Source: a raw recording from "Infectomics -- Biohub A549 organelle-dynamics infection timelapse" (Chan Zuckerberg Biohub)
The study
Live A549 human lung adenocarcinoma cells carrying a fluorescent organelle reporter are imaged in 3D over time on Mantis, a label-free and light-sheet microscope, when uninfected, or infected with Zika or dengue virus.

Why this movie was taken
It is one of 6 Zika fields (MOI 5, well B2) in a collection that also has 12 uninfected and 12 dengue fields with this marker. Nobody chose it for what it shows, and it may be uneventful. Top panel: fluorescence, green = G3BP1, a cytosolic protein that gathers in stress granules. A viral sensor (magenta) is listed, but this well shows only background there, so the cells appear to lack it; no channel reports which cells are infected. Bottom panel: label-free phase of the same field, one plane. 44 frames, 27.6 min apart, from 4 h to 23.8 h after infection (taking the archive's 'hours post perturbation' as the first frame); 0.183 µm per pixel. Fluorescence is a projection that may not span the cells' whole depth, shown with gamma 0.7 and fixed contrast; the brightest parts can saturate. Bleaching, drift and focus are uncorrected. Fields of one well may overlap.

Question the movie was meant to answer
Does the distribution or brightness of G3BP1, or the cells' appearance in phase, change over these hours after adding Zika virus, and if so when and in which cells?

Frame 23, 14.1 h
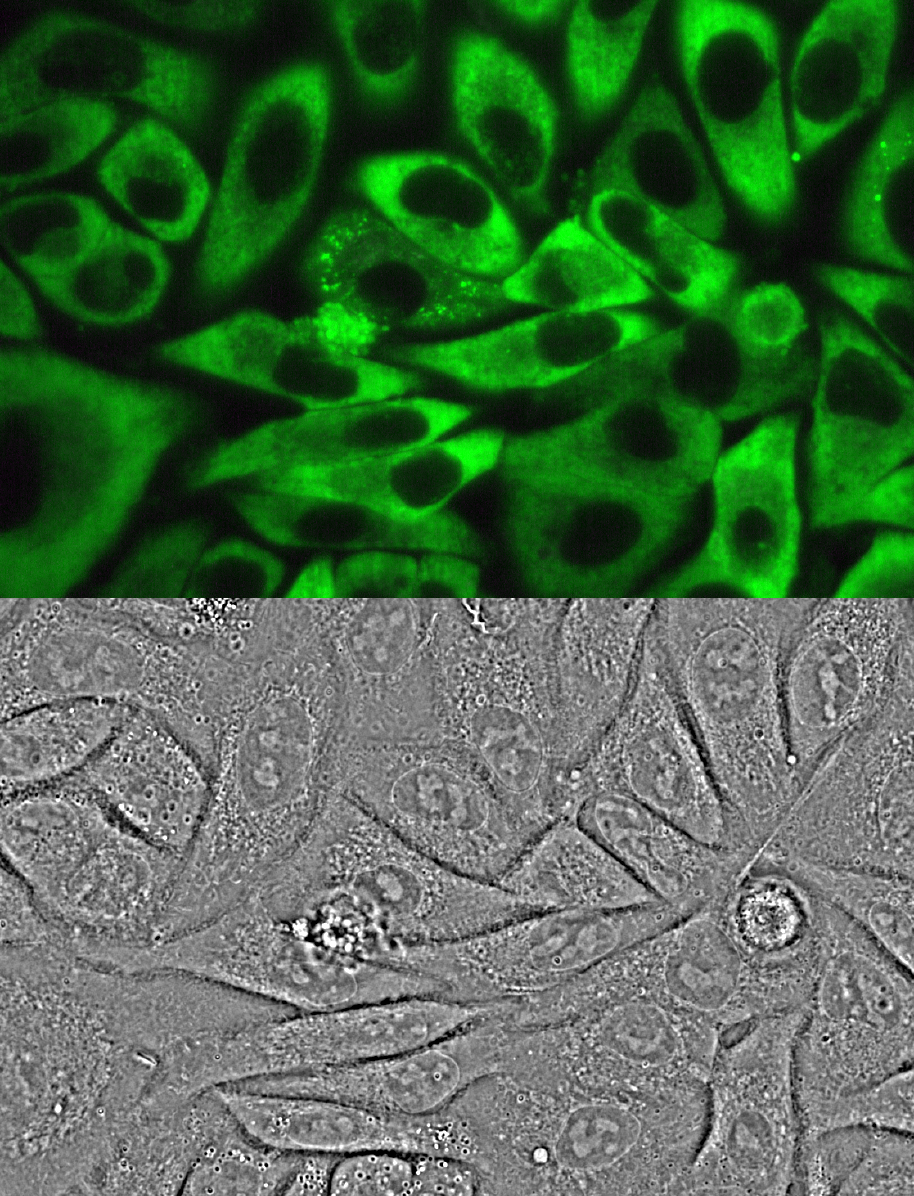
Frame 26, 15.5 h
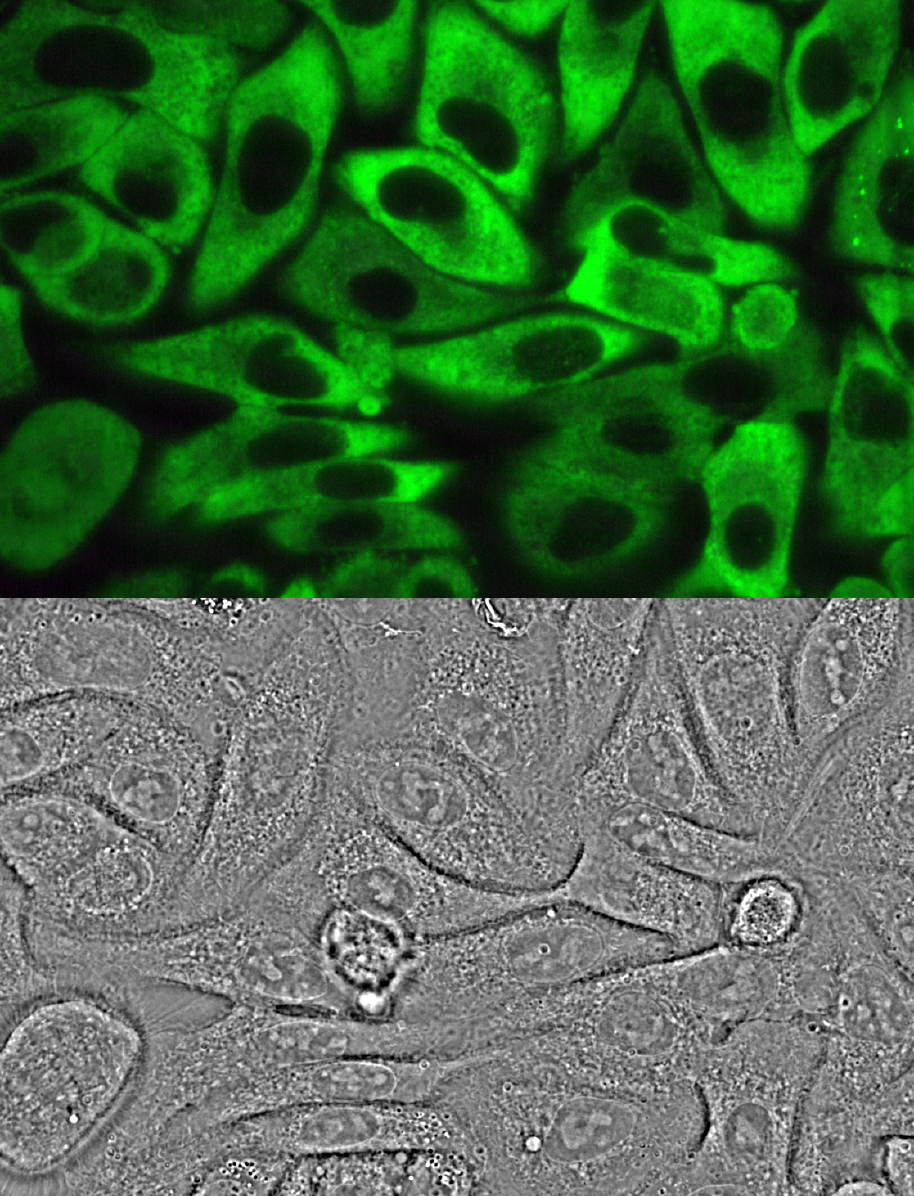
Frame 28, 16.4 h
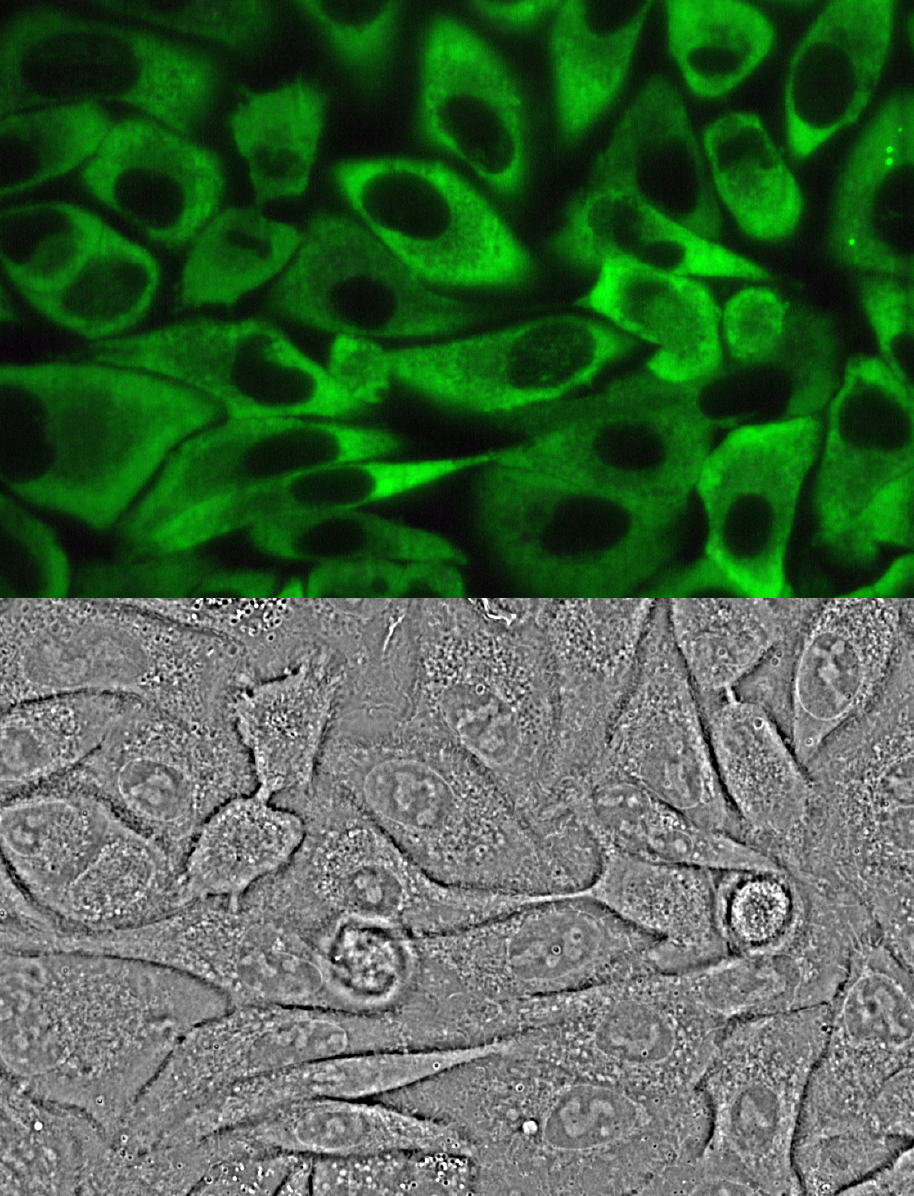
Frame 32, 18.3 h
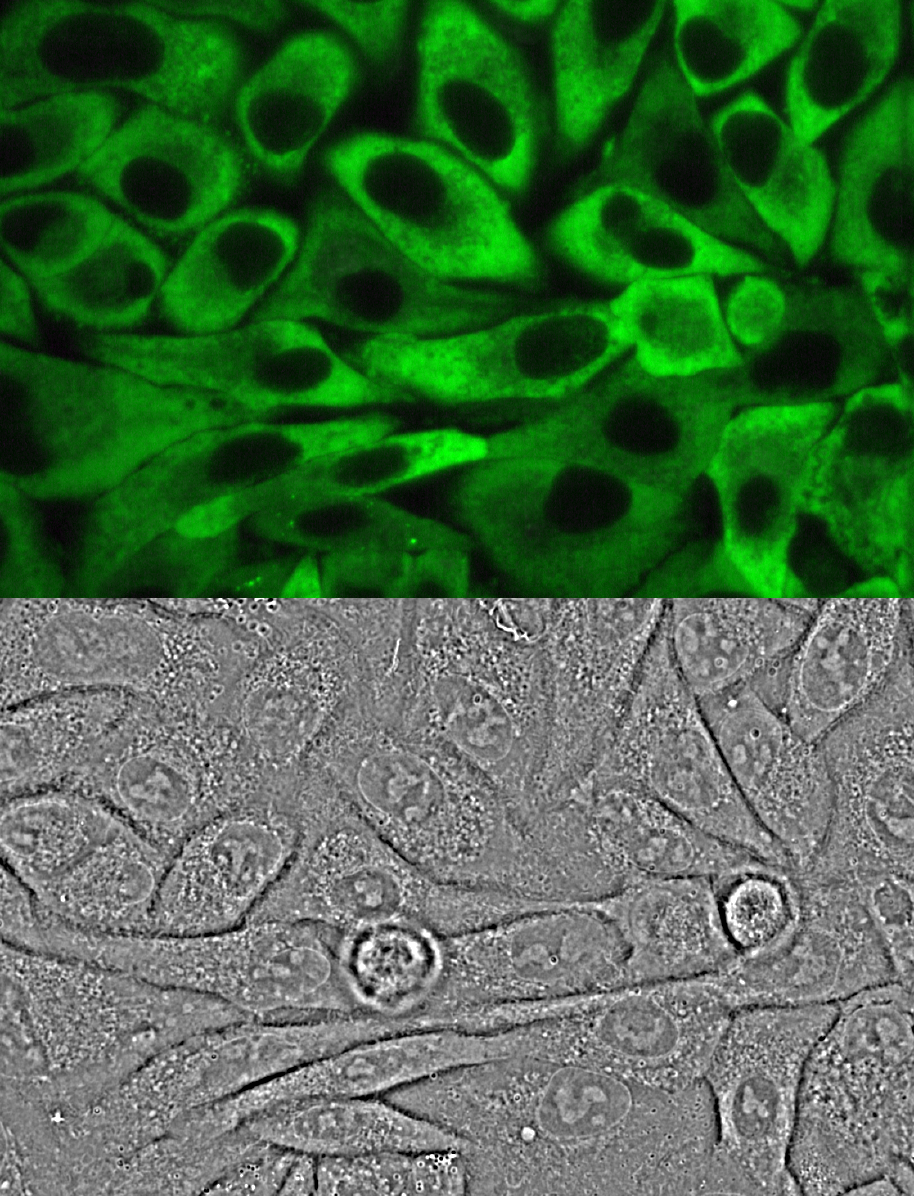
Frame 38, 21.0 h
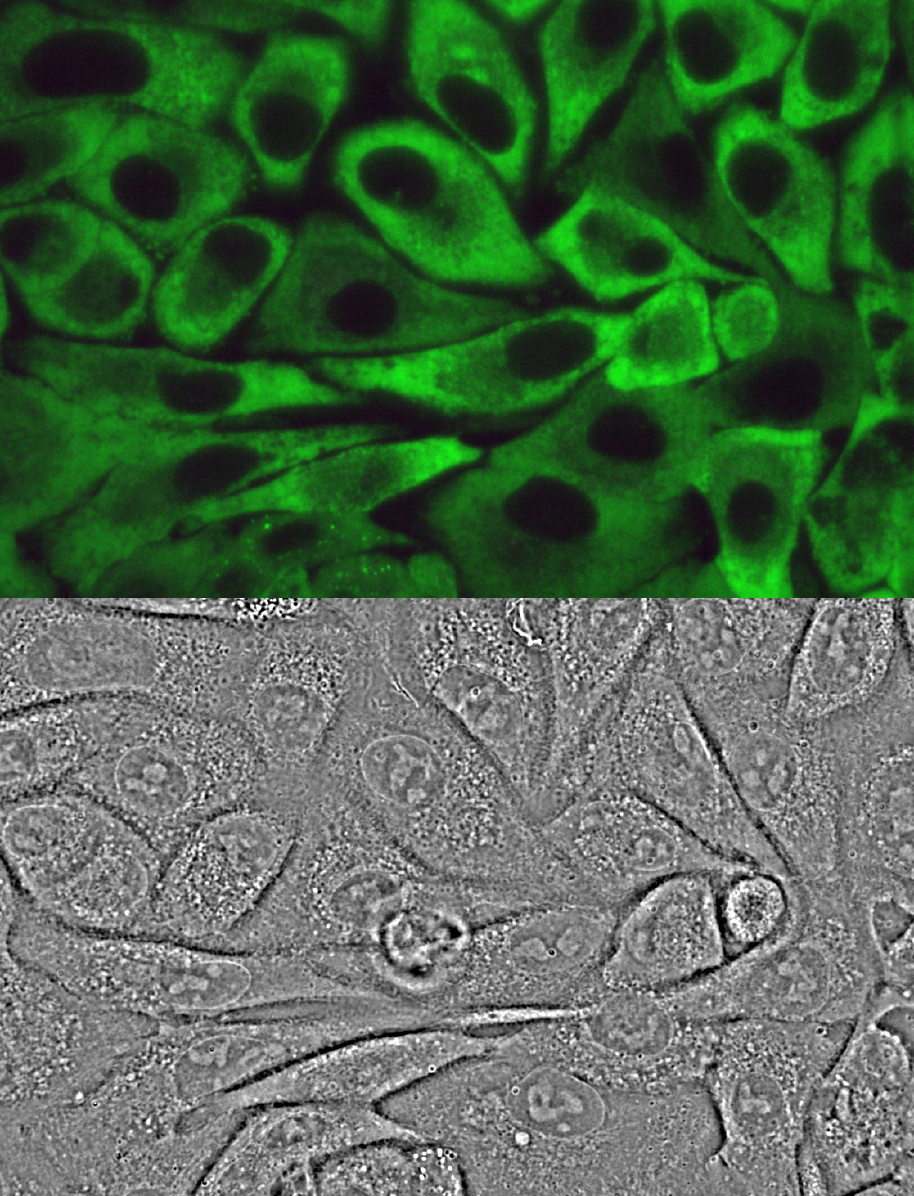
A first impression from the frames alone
Granules appear as a dying neighbour arrives, clear as the corpse compacts, and the host cell dies beside the remnant about 8 h later. Seen: the middle cell becomes punctate at 13.7 h, when the detached mass already hovers near it. The mass lies on its margin at 14.1 h, the puncta clear by 15.5 h, and the remnant stays there until this cell collapses into blebs at 22.9 h. The notes treat granules and mass separately. Inference: the dying cell might deliver a signal such as viral RNA, virus, ATP or contact stress. Alternatively the puncta are the cell's own infection response, captured debris, or the coincidence is chance. Puncta appearing before clear contact weakens a contact-only explanation.

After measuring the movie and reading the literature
Granules beside a corpse, probably a coincidence
One lung cell in a Zika-treated well formed protein granules for about two hours as a dead cell drifted over it, but six of the seven granule-forming cells whose start I checked had no such corpse on them, so the corpse is probably not the cause, although no test here can rule it out.

The tests that would settle cause could not be done: nothing marks infected cells, there is no frame between 13.2 and 13.7 h, no 3D stack, and my automatic corpse-proximity test failed. What follows is one event plus counts made by eye.

Seen: the middle cell has 0-10 puncta until 13.2 h, 32-46 from 13.7 to 15.1 h, and 6 at 15.5 h. A blebbed dead cell arrives in the same interval, lies on its margin at 14.1 h and stays as a remnant; the cell collapses at 22.9 h. At 13.7 h puncta already occupy both ends of the cell while the corpse is an out-of-plane blur over one tip and the next cell; by the next frame it has moved about 30 um. It is a drifting body. Puncta vanish while it remains.

Of seven punctate cells inspected at onset, across four Zika fields of one well, six had no blebbed corpse on them. Of three inspected cells touching a corpse, none showed obvious puncta, though two are bright cells or judged only by eye. Two uninfected fields gave no cluster in 88 frames; four Zika fields gave clusters in 11-22 of 44 frames each. Fields may overlap and controls are sparser, from one well.

Against my reading: the quick clearance of this cell is not shared by several of the others, which stay punctate or relapse for hours; in field 000000 two later clusters lie beside debris or corpses, with order unresolved; the kidney-nucleus neighbour rises slightly in the same frames.

The later death is not tied to the remnant in these cells: two nearby cells without it collapse within an hour, and the cell still bearing it lives to the end.

The display could affect faint puncta: the fluorescence is a partial-depth projection with gamma and fixed contrast, and the 28-min sampling compresses order. It could hide granules above or below the slab, and could hide a corpse out of plane, as in frame 22, so "no corpse" means none seen in one phase plane. It is unlikely to have created a fourfold or larger rise in one cell with little change beside it.

Best explanation, about 70% and inferred: a stress-granule response of the cell itself to infection. Nearest opened paper: about 10% of Zika-infected Huh7 cells hold granules at 24 h. In A549, Zika-induced eIF2alpha phosphorylation begins after 12 h. What remains new is only the live timing of one episode. A soluble signal or the corpse itself is not excluded.

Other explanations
Corpse-delivered contact, debris or RNA: about 12%. For: coincidence within one frame; the other2 puncta beside corpses. Against: 6 of 7 onset cells without a corpse; 3 of 3 touched cells unresponsive; puncta at both ends at once. A responder that happens to be uniquely sensitive is not excluded.
Diffusible paracrine signal: about 10%. For: two distant cells in main share onset frame 22, two adjacent cells in other5 start close together. Against: cells between them do not clearly respond (kidney cell rises only to 7-13).
Engulfed or overlying debris: about 4%. Against: present before landing, on both sides of the nucleus, gone while the corpse remains.
Focus, projection or display artefact: about 4%. Against: frame-locked changes are weak in neighbours. Other5 dims or defocuses at frames 29-30, so its late counts are weak.
Later death caused by the remnant: not supported. One left neighbour without it collapses at frame 43 and one bottom cell without it at 44, while the cell still carrying it lives. Only one cell with the remnant died, so no rate can be compared.

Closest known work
Nearest: PMC6613768 (passages opened): Huh7 cells, Zika MOI 5, fixed at 24 h; about 10% of infected cells hold TIA-1 granules, 1-25% depending on marker. Same: granules in a minority of Zika-treated cells. Differs: fixed, other cell line, no duration, no corpses. What is left as new here is only the live timing of one roughly 2-h episode in an A549 cell.
PMC10653888 (passages opened): A549, Zika MOI 3; PKR-dependent eIF2alpha phosphorylation after 12 h, peaking at 24 h; fits an onset near 13.7 h. No live granules in the passages read.
PMC8976915 (passages opened): calicivirus; virus-free supernatant makes cells form G3BP1 granules within 10 min, gone 20 min after removal. Closest to the first reader's inference; soluble signal, not a corpse.
PMC13497286 (passages opened): live G3BP1 imaging in MHV and SFV infection; granules form and dissolve as infection advances. Different viruses.
Ruggieri et al. 2012 (oscillating granules): seen only as a reference in PMC6513825, original not opened.
Two searches for granules induced by a dying or engulfed neighbour found no matching report (titles and openings only).

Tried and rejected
First spot scan gave no output. Loose spot count had about 200-600 hits per frame in every movie and did not separate episodes; replaced by an edge-excluding density measure that recovers the visible main event, which also picks up some dying cells (main frame 42) and is not corrected for cell density. Right-edge polygon is noisy: 12 spots already at frame 17. Automatic corpse finder flagged 9-68 objects per frame in all movies, so its distances are discarded and no enrichment test is claimed. Corpse tracking by maximum phase texture jumped between objects and was dropped. The order of puncta and corpses in other2's upper-right cells was not followed frame by frame.

